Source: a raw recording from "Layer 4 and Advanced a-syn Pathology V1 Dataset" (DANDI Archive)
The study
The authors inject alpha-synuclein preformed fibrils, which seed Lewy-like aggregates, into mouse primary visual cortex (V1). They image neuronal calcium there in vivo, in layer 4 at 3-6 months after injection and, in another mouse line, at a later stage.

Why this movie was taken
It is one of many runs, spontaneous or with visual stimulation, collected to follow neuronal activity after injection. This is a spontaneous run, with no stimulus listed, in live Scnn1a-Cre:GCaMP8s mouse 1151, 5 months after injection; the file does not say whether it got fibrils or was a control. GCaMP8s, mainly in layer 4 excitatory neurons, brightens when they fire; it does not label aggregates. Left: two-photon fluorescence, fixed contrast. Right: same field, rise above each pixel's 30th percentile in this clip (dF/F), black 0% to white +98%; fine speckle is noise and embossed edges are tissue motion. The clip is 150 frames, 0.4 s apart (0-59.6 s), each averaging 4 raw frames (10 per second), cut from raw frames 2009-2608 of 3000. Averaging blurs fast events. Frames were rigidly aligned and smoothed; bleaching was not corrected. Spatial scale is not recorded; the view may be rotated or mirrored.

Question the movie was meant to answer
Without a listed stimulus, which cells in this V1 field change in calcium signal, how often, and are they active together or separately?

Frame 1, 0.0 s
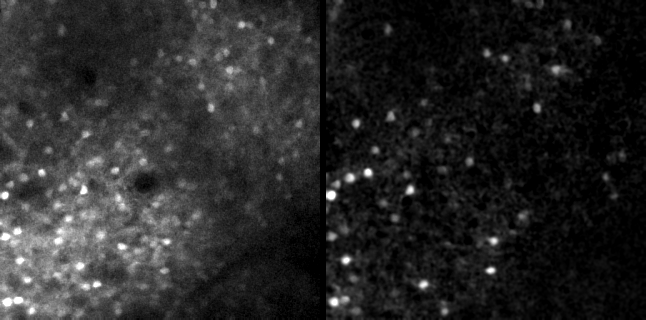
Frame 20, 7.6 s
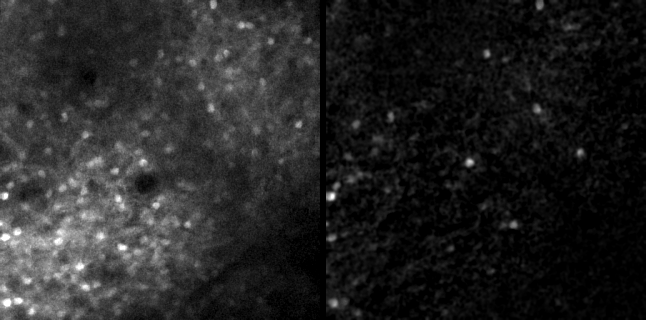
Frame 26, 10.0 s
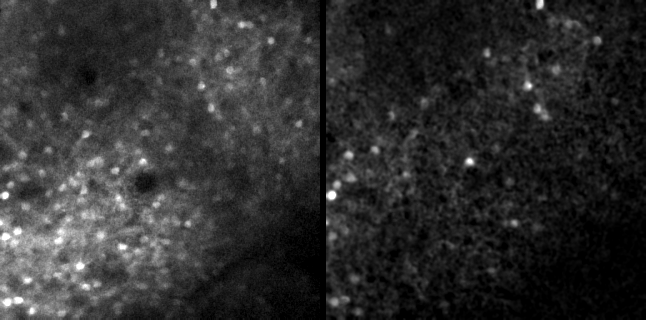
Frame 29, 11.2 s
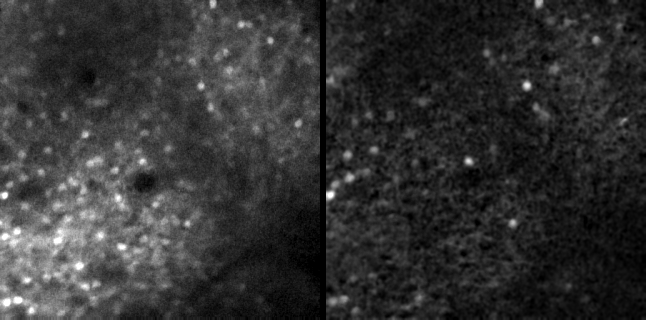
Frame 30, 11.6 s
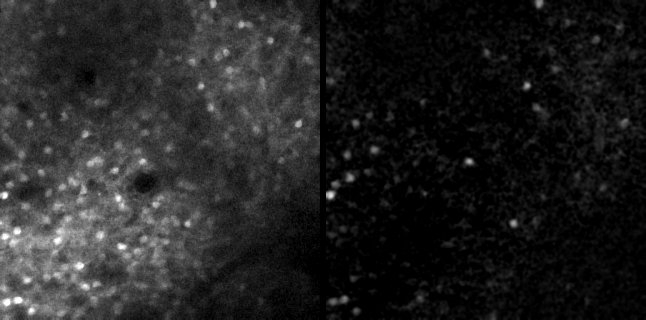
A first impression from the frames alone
The set of neurons active at the start of the minute largely returns at about 48-60 s, and partly at 34-36 s. Seen in frames: comparing close-ups by eye, about seven somata raised at 0-1.6 s reappear at matching positions in the final 12 s. They are the upper-edge soma, the later-dominant central soma (only moderate at 0 s), the outermost row cell, a lower-centre soma, two lower-margin somata and a far-flank soma. The lower-centre and far-flank somata are also up at 35.6-36 s. Most are silent or weak at 13-30 s. This match looks stronger than my summary's 'more weakly'. Established knowledge: spontaneous cortical activity can replay recurring ensembles. Inference: either an ensemble is re-entering, perhaps with arousal, or the focal plane returned to its starting depth. The rest of the row does not return with these cells and new cells are present, so simple refocusing would have to be selective.

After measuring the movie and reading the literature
Some starting neurons switch on again together
In one minute of mouse visual cortex imaging, 19 of 39 cells bright at the start were bright again in the last 12 seconds, eight of them rising at the same moment; the cause, real group activity or a small focus change, was not settled.

The test that would settle the cause, axial position measured from an image stack with behaviour alongside, cannot be run here. What follows is what was seen, then what it may mean.

Seen. Of 39 cells raised in the first 2 s of this spontaneous V1 clip, 19 are raised again in the last 12 s, where 6 would be expected by chance and 11 after matching for region and activity (p = 0.0014). The match weakens among the strongest signals: 10 of 29 and 6 of 20 at stricter thresholds, p = 0.025 and 0.059. 'Largely returns' is thus too strong: only 14 of 39 hold half of their early level over the last 4 s, and 14 of 33 late cells are new. At 34-36 s only 5 of 39 are up.

The sharpest part is a step at 48.4 s, in which eight starting cells rise together. Independently shifted traces give four on average and six at the 99th percentile (p = 0.001, corrected over all steps). Others rise seconds apart.

Untested: the cause. A co-active group under shared drive is my best reading, at about 60%. At the step, vessel ratio, neuropil and stable-cell contrast are ordinary and local shifts negligible; across the clip no cell falls below -15%. But several measurements point the other way. Masked tissue texture is early-like again in the last 4 s (+0.30) and changes more than usual around 48 s (3rd percentile), although directly after the step it is not yet early-like. Stable cells lose contrast at both ends. In-sample regression on regional neuropil removes the correlation, while an out-of-window fit keeps 0.41. A common time shift gives p = 0.15 and a symmetric recurrence measure p = 0.87. A return of the focal plane stays at about 25%, independent slow activity at about 15%.

None of five other movies repeats the start-to-end return, though all have some recurring blocks. Averaging four frames cannot create seconds-long returns, but where the clip was cut decides that the match falls at its two ends, and rigid alignment leaves axial motion uncorrected.

The record reports no analysis; no paper for this dataset was found. Recurring spontaneous V1 ensembles are established in layer 2/3 (PMC8376248). Layer 4 targeting and the fibril setting remain as new context only, and this mouse's injection is unknown. Verdict: a real but partial recurrence in one clip, of a known kind if neuronal.

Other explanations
1. Focal-plane or tilt return, about 25% as main cause; not excluded.
For: texture with all ROIs masked resembles the early texture again in the last 4 s (+0.30) but not at 14-20 s (-0.35) or 34-36 s (-0.21); it tracks activity (lag-detrended r about 0.6) and removing 2 texture PCs abolishes the correlation (-0.37, -0.49; the shifted-PC null also reaches -0.61). Stable-cell contrast is lowest at both ends (.92, .96). Texture correlation across 48.4 s is low (.962, 3rd percentile), similar to the 25-s jolt (.959-.963).
Against: directly after the step texture is not early-like (0.00) though activity is (0.23); the low texture stretch spans frames 116-123, starting with an earlier event in non-early cells. Vessel ratio .325 early, .320-.333 throughout; no ROI falls below -0.15 in any epoch. Out-of-window fit on vessel and contrast proxies leaves r = 0.47. Vessels may be insensitive to a few microns; PMC7318612 says somata change relatively little for a few microns. Unlabelled weakly active cells can also move texture.
2. Independent slow activity of busy cells, about 15%. For: plateaus give few effective samples, common-shift p = 0.15, few cells at strict thresholds. Against: independent-shift null, p = 1e-5 among cells active after 16 s, the joint step.
3. Neuropil contamination alone: unlikely; r .37-.38 at coefficients 0, .7 and 1.0.
4. Projection, averaging, excerpting: single plane, so no projection. Four-frame averaging blurs onsets, so 'same moment' means within about 0.4-1.2 s; it cannot make seconds-long returns. Excerpting decides that the match sits at the two ends of the clip, and the right panel's in-clip 30th-percentile baseline sets what counts as raised. Rigid alignment cannot correct axial motion.
5. Fibril pathology: not testable; injection unknown.

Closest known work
PMC8376248 (opened, passages), nearest: Long-term stability of cortical ensembles. Same: recurring spontaneous V1 ensembles, awake mice, two-photon calcium imaging, circular-shift surrogates. Differs: layer 2/3, GCaMP6, days to weeks, no fibrils. Left as new: only layer 4 targeting and the fibril-study setting, neither tested here.
PMC8643497 (opened, passages): fibril-seeded mice, spontaneous activity and synchrony. Differs: somatosensory layer 2/3, striatal injection, 9 months; correlations raised during whisking, not stationary; no recurring set in the passages read.
PMC7318612 (opened, passages): z-motion correction; bears on the focus rival.
PMC4338011, PMC11015011, PMC6971207: abstracts only.

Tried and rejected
- Splices and xy shift: none; quadrant shifts across the step 0.05 px or less, early versus late in the clip up to 0.15 px.
- Neuropil coefficient 0/.7/1: no change.
- Pure spatial clustering: rejected by matched permutation.
- Symmetric recurrence: negative, p = 0.87.
- Texture-PC and neuropil regression as a focus test: indecisive, overlapping shifted nulls in most versions and regressors that contain activity.
- Enrichment near 34.4 s (5 of 6 at frame 87, p = 0.0009 uncorrected): not kept, since 5 cells is within the null maximum (95th percentile 5).
- Same cells in other runs: no registration.
- Raw frames, z-stack, pupil, running: not available to me.

